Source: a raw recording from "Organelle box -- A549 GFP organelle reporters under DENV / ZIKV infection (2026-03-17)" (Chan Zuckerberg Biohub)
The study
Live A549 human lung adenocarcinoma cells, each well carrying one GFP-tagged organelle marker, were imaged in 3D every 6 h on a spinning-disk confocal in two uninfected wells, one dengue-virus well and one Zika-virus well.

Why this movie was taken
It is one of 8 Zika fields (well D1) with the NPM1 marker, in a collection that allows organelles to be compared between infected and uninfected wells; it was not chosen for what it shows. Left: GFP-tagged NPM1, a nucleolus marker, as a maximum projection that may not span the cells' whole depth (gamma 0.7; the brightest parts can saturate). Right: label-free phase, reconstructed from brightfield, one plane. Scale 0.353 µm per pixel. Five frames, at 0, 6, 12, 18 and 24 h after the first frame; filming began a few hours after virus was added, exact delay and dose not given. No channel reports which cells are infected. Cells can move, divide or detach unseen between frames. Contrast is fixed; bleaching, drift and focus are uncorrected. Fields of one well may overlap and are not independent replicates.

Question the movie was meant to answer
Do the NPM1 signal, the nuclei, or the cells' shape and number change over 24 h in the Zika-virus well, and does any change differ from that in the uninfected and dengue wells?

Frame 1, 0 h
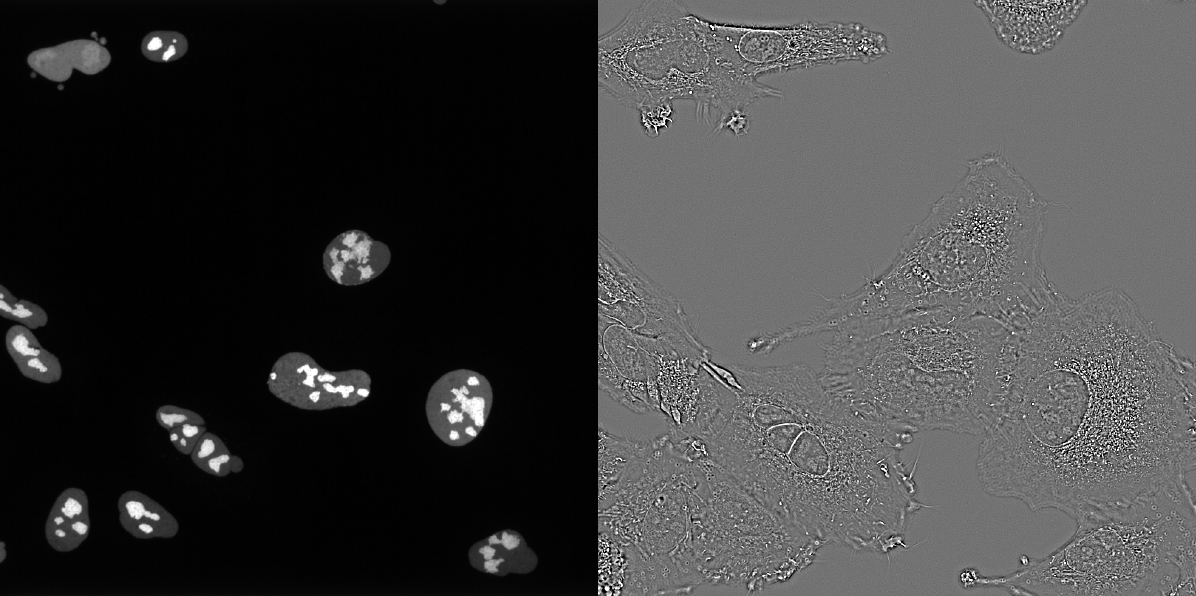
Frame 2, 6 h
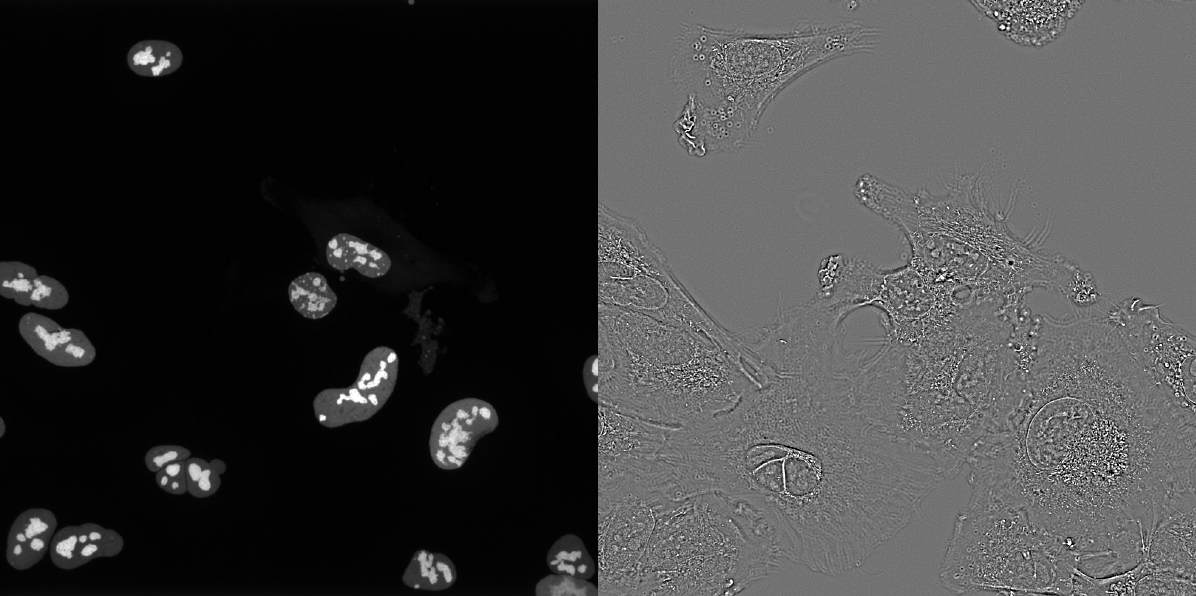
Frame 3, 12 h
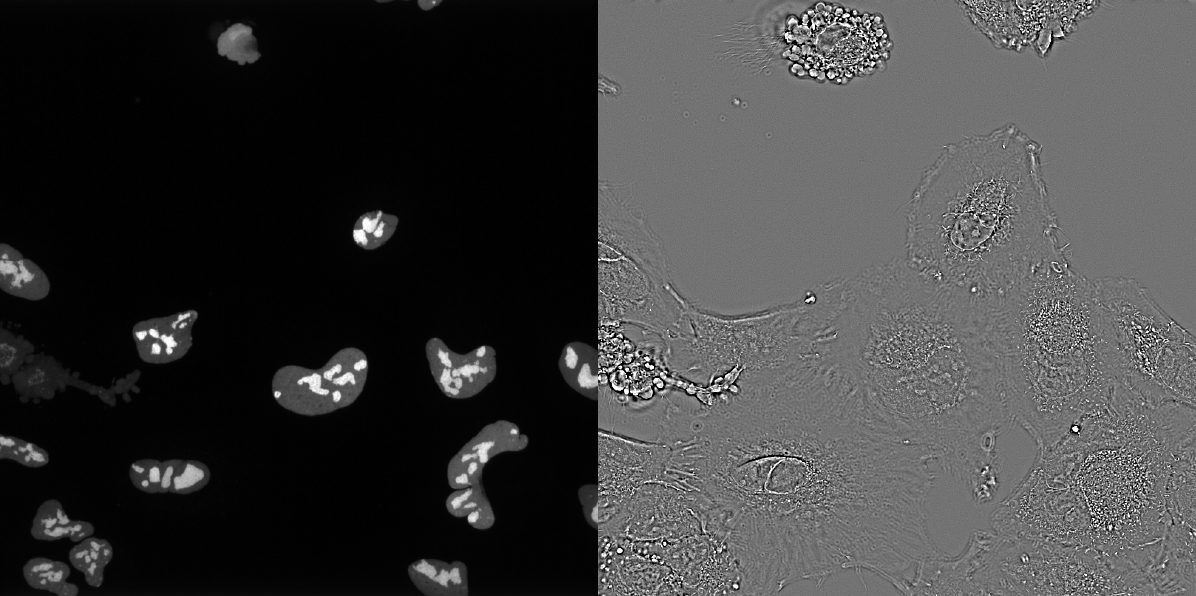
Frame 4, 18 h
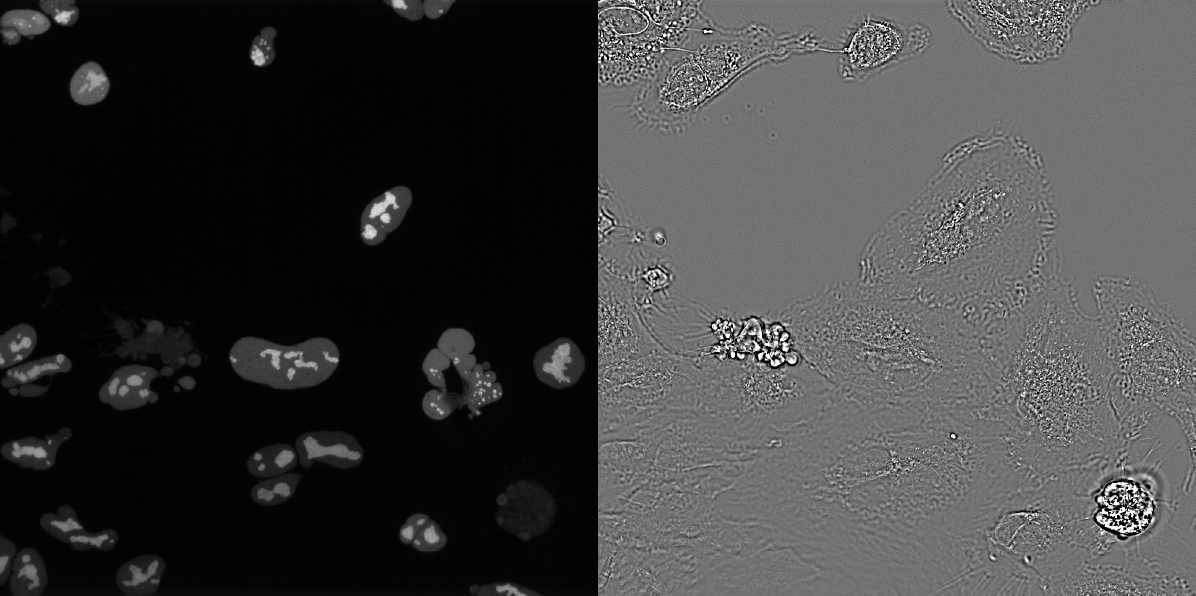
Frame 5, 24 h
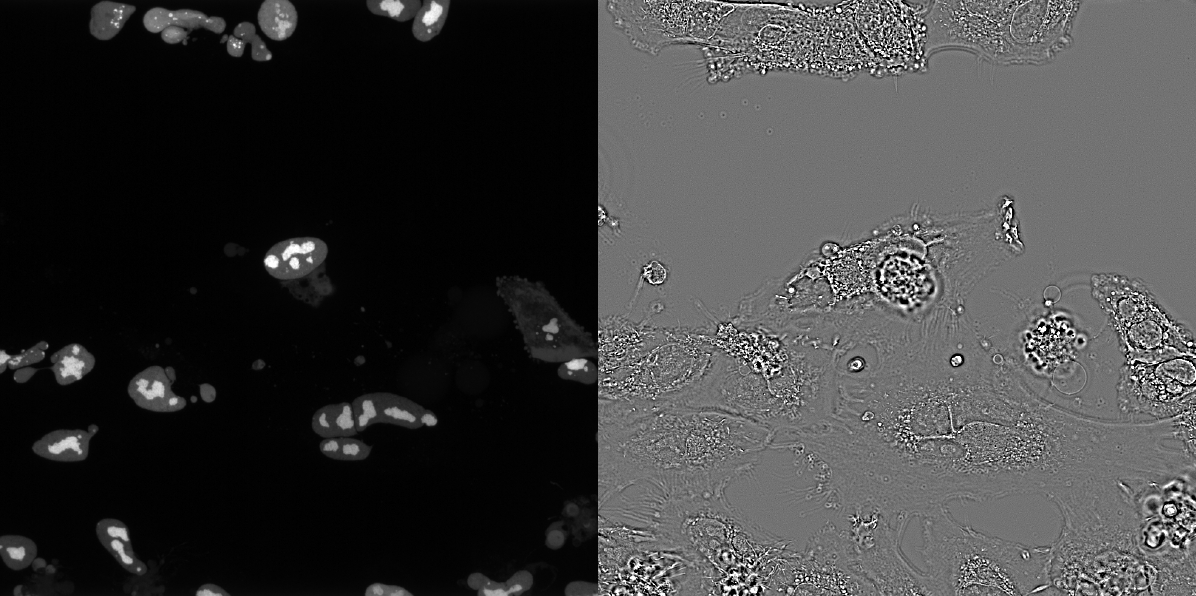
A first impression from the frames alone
One ring-shaped nucleus holds lobes with different NPM1 states side by side. Seen: at 18 h the upper lobes are smooth and almost evenly filled with NPM1, a lower lobe has a few bright foci, and the right-hand part holds many tiny foci, some apparently hollow, with faint strands near the central gap. Established: nucleoli form around rDNA and rRNA, and NPM1 in a compartment without them stays dispersed. Inference: the lobes may be separate or narrowly joined compartments, with rDNA in only some. If so, one cytoplasm contains a natural test of nucleolar nucleation, because all lobes share the same virus exposure and stress signals. A uniform rRNA-synthesis block would not easily explain the difference between lobes. This goes beyond the ring shape already noted, and it favours missegregation or fragmentation over a purely cell-wide nucleolar stress.

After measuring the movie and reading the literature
Ring-shaped nucleus with unevenly shattered nucleoli
In one cell (1 of 1) from the Zika-treated well, a ring-shaped nucleus held many tiny nucleolar spots spread unevenly among its four main lobes, but all four lobes had some, and six hours later only faint spheres and a rounded granular cell were at that place.

This is one nucleus in one frame, and the tests that would decide it (z-stack, rDNA, DNA, lamin, infection and death markers) cannot be run here. At 18 h a spread cell contains a ring-shaped nucleus with NPM1 foci unevenly spread among its lobes. The right-hand part, 30% of the projected area, holds 14 of 24 foci at the middle threshold (p = 0.006, post hoc), and the share of signal in foci rises from 3% in the top lobe to 24% on the right. A first, less strict count was not significant (14 of 32, p = 0.12). The key contrast, focus-rich against focus-free lobes, fails: 4 of 4 main lobes carry similarly bright foci, and only the outer bulges of the upper two are smooth. Hollow foci were not resolved.

The time course is suggestive. Of two possible 12 h predecessors, one lies at the same place and has two large nucleolar components; the other was already multilobed with eight. The largest focus at 18 h is 4.5 µm², against 111 or 44.5 µm². At 24 h faint spheres and debris lie there beside a rounded granular cell. I infer nucleolar break-up in a stressed, possibly dying nucleus. Against this, nucleoplasmic NPM1 is not higher than in either candidate, swelling is not shown, and a similar oval spotted nucleus appears at both 18 and 24 h in another Zika field, so the state may not be quickly fatal.

The first reader argued that uniform stress could not make lobes unequal. It could, if unevenly placed nucleoli broke up where they lay; that too is untested. Lobes without nucleoli are ordinary here, found in uninfected and dengue wells. Unequal rDNA is neither required nor excluded. A failed or abnormal mitosis with prenucleolar bodies is the main rival: ring nuclei mark chromosome instability, and the GFP total does not exclude division if the second candidate is the parent. The projection could hide foci or stack layers and so could produce part of the unevenness, though not easily the foci.

The ring recurs in 0 of 5 other movies. Detector hits at 18-24 h were 10 of 149 Zika objects, 2 of 95 uninfected and 2 of 50 dengue, mostly not this state by eye; no viral effect is claimed. The nearest paper opened, PMC5709411, reports NPM1 leaving nucleoli in Zika-infected neural cells, with nucleolar number unchanged. What remains is a single example of uneven foci in a ring nucleus, of low interest. The record reports none of it.

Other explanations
1. Failed division, mitotic slippage or abnormal division with prenucleolar bodies in a re-forming nucleus (about 25%). For: ring nuclei are a known chromosome-instability shape (PMC10822581); many small foci fit early G1; 6 h is long enough for an unseen mitosis; total signal from B would be x0.57. Against: the cell is spread at 18 h; oval spotted nuclei exist.
2. rDNA in only some lobes, the first reader's reading (about 10%). For: unequal foci; if B is the predecessor, lobes already existed at 12 h. Against: 4 of 4 main lobes contain bright foci; lobes lacking nucleoli occur in controls too. rDNA FISH is the needed test and cannot be run.
3. Projection as the main cause (about 15%). The archive's maximum projection may not span the cell, may stack layers, and may omit foci in the top lobe's smooth bulge. Against: foci are similarly bright in all lobes. Not excluded without the z-stack. It could not easily create the foci themselves.
Display or noise artefact: rejected; no saturation, smooth-lobe SD 11 on mean 199 against foci up to 682.
Virus cause: cannot tell; one Zika well and no infection marker.

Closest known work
Nearest: PMC5709411 (passages opened). Zika infection or capsid lowers nucleolar NPM1 and nucleolar area and raises nucleoplasmic NPM1 in rat neural progenitors and neurons. Same: less NPM1 in nucleoli. Differs: fixed non-A549 cells, nucleolar number unchanged rather than increased, nucleoplasm raised (not shown here), no lobes compared. Left as new: only one example of uneven foci among lobes of a ring nucleus.
PMC9093132 (passages opened): Zika causes multilobed nuclei and micronuclei in human neural progenitors, less in other lines; no NPM1 by lobe in the passages read.
PMC10822581 (passages opened): toroidal nuclei as a chromosome-instability marker; no nucleolar content found.
PMC5705821 (passages opened): actinomycin D or lamin B2 loss gives nucleolin aggregates; cites interphase prenucleolar bodies in hypotonic stress, a lead for the small foci.
PMC8015717 (passages opened): nucleolar territories tied to rDNA chromosomes; supports the premise, not its use here.
PMC13288479 (passages opened), PMC10754076 (passages opened): Zika replication compartments cluster beside the nucleus; no ring nuclei or NPM1 in the passages read.

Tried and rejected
A first focus count with a local 40th-percentile background gave no significant right-lobe excess (14 of 32, p = 0.12) or top-lobe deficit (7 of 32, p = 0.19). It included lobe-edge false positives (peaks ~160-205, nucleoplasm level), so a white-tophat count with edge erosion replaced it; the change was made after seeing the result. By area of focal mask the lower-left lobe (0.32) exceeded the right lobe (0.28) in that first count, so 'right lobe highest' depends on method. Phase-panel drift estimate unusable; GFP gave up to ~20 px. The lobe-heterogeneity detector mostly found ordinary nucleolus-free lobes or merged nuclei. The spotted-nucleus detector is unreliable. A 24 h GFP sum used a fixed box with negative values clipped, so it is approximate. Searches for hypotonic prenucleolar bodies and toroidal nuclei could not be run, search limit reached. Withdrawn from the first draft: nuclear swelling as shown, raised nucleoplasm in the ring, and absence of division from the GFP total.

